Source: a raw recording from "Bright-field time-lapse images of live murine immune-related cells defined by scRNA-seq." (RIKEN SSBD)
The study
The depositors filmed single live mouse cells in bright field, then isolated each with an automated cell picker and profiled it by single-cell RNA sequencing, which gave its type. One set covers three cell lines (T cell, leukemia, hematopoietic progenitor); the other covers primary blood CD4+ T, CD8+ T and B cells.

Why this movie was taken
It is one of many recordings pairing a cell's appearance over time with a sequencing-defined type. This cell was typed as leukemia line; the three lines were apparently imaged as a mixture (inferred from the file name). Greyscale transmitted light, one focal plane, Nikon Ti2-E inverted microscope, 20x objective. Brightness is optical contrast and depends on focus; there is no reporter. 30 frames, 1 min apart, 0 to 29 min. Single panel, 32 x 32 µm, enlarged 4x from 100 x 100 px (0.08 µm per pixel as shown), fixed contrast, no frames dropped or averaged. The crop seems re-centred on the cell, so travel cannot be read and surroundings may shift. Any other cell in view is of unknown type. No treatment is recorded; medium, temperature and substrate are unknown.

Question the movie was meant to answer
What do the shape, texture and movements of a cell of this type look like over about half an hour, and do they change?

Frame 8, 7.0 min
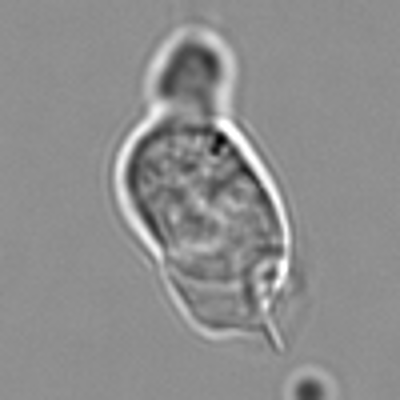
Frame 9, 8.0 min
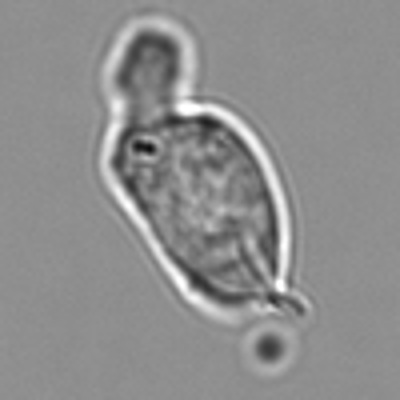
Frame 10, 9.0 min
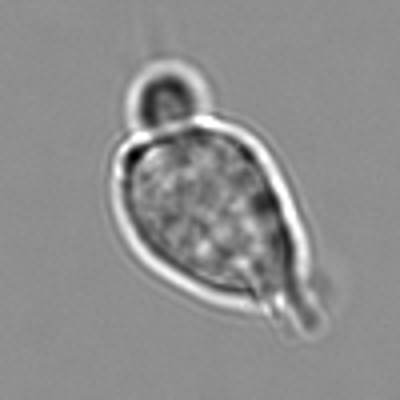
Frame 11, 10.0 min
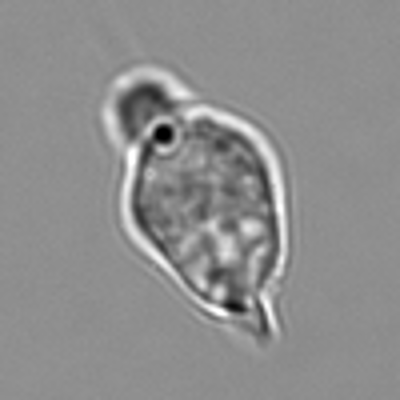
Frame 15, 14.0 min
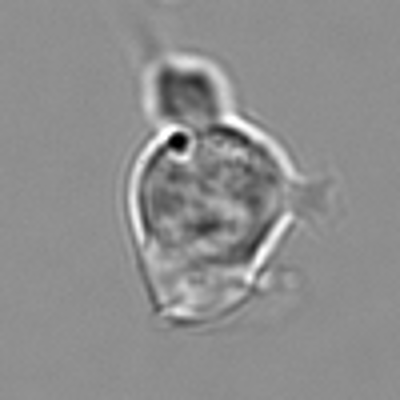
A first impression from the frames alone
Spikes, cones, ridges and sheets may be one free-standing lamella folding, turning edge-on and reopening. Seen: spikes at 5 min, a cone with axial lines at 6 min and a sheet at 7 min; then a forked spike at 11 min, a cone with a long bright ridge reaching deep into the body at 12 min and a ruffled sheet at 13 min. At 23 to 25 min the order runs sheet, spike with ridge, then broad fringe, so the change goes in both directions. Each ridge is continuous with the spike and overlies or underlies the body, which a simple filopodial bundle at the edge would not readily produce. Inference: the front may be a lamella only partly attached to the substrate that flips between face-on and edge-on. Free three-dimensional lamellae are known in crawling leukocyte-like cells. The alternative is separate cycles of actin assembly and collapse.

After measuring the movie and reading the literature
Leukemia cell's front alternates between spikes and sheets
One crawling mouse leukemia cell shows thin sheets at its front in some frames and narrow spikes in others, once with a strong ridge running into the cell; this fits known short-lived membrane sheets, and one picture a minute cannot show whether it is the same sheet folding and reopening.

What this movie cannot decide comes first: whether one sheet folds and reopens needs the same sheet followed in 3D every few seconds, and here there is one plane and one frame per minute.

Seen: the front of this cell alternates between narrow spikes (frames 6, 12, 13, 25) and thin sheets (8, 14-16, 24), and frame 8 shows a sheet with a spike along its side.

The most striking claim was that each ridge runs from the spike into the body. I scored 8 frames. Against 720 radial lines in three round cells, 3 of 8 ridges (frames 12, 13, 25) exceed all lines. Against 912 lines in three moving cells, including spike-free frames of this one, only frame 13 stands out (1 line reaches it); frames 12 and 25 are each matched in 14 of 38 control frames. So one ridge is strong and the claim for every ridge fails. A dark-to-bright change suggesting tilt through focus appears in 2 of 4 ridges tested, and projection over thick cytoplasm could also cause it.

The alternation recurs in 2 of the 5 other movies opened, both leukemia. A clear ridge recurs in 1 of 5: plate8_75 goes from sheet to forked spike with ridge to fan to sheet in frames 8-11. One leukemia cell and two progenitor cells stayed round and show none of it; cell type and motile state cannot be separated.

Is it one lamella? Tip direction stays at 69 ± 11 degrees over frames 4-13 (n = 9), and that persistence favours one structure over brief separate sheets, although a stable cell axis would do the same. Against it, frames 15 and 16 have protrusions at several sites and frames 21 and 22 on opposite sides. In HL-60 cells, lamellae are free-standing, start as linear ridges, live about 60 seconds, and about 75% collapse into filopodia-like lines (PMC5614560, opened). At one frame per minute, successive pictures may show different sheets. Folding and unfurling of ruffles is in print for optogenetically driven epithelial cells (PMC8042924).

Best reading, about 65%: ordinary turnover of leukocyte-type lamellae seen at varied tilt and stages of collapse. Reversible flipping of one sheet, 15%; separate filopodia, 12%; optical artefact for the ridges, 8%. Attachment to the substrate and actin mechanism are untested. Enlargement, halos, saturation and single-plane projection could produce some ridges, but not the spikes and sheets outside the body. The record reports nothing on this and no paper was found. Low interest: a label-free example of known behaviour.

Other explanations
(a) One persistent sheet flipping or folding edge-on and reopening (first reader): 15%. For: steady tip direction over f4-f13; f8 sheet with spike-like border; order runs both ways (f24-26; plate8_75 f8-11). Against: several protrusion sites at once (f15-16), opposite sides in f21-22. Its deciding test, sheet area and identity in 3D, cannot be run; 1 min sampling equals the published sheet lifetime.
(b) True filopodia or retraction fibres separate from the sheets: 12%. For: split thin tips in f6 and f12; 7 of 8 ridge scores are not exceptional among moving cells. Against: the strong f13 and plate8_75 f9 ridges run several µm inward.
(c) Focus, halo or processing artefact makes the ridges: 8%. For: single plane, projection of objects above or below the body, halos, saturation, bicubic enlargement; similar-strength lines occur elsewhere in moving cells. Against: constant background; f13 and plate8_75 f9 are hardly matched by any control line. The spike and sheet outlines themselves lie outside the body and are not explained this way.

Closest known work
Nearest: PMC5614560 (eLife 2017, HL-60, lattice light-sheet; opened, passages and a long section). Same: free-standing lamellar sheets in crawling leukocyte-like cells, interleaved into rosettes; born as linear surface ridges; about 60 s lifespan; about 75% collapse into filopodia-like lines; hard to recognise in 2D. Differs: human neutrophil-like cells, labelled, 3D; passages read do not describe one sheet turning edge-on and reopening. Left as new: only a label-free view in mouse leukemia-line cells; the reversible flip would be new but is untested here.
PMC8042924 (BMC Biol 2021, optogenetic Rac1, RPE1; opened, passages). Same: sheets fold, collapse and unfurl with rotation. Differs: epithelial cells, forced Rac1, dorsal ruffles.
PMC8355319 (Nat Commun 2021, macrophages; opened, passages). Same: curving, colliding ruffles; discusses 'tentpole' spikes with veils. Differs: macropinocytosis.
PMC2538570 (abstract opening only): lamellipodium-to-filopodium transition in vitro.

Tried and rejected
1. Whole-cell line detector: the first version returned no output; the second did not separate this cell from round ones (maximum 124 against 129), which goes against the ridges as an unusual feature, though it probably locked onto outlines and coarse texture.
2. My earlier statement that f12, f13 and f25 ridges are all confirmed rested on round-cell controls only; the moving-cell control leaves f13 alone, so it was narrowed.
3. Sheet area from threshold segmentation: thin sheets partly fell into the body, f7 and f8 split poorly, debris entered f9, f12, f13. Areas not used, so the proposed refutation (sheet area falling to near zero) was not tested.
4. A temporal-order test was not attempted: two or three episodes at 1 min are too few.
5. The plate8_75 f9 score in a check (39) used wrong coordinates, replaced by a check (78).

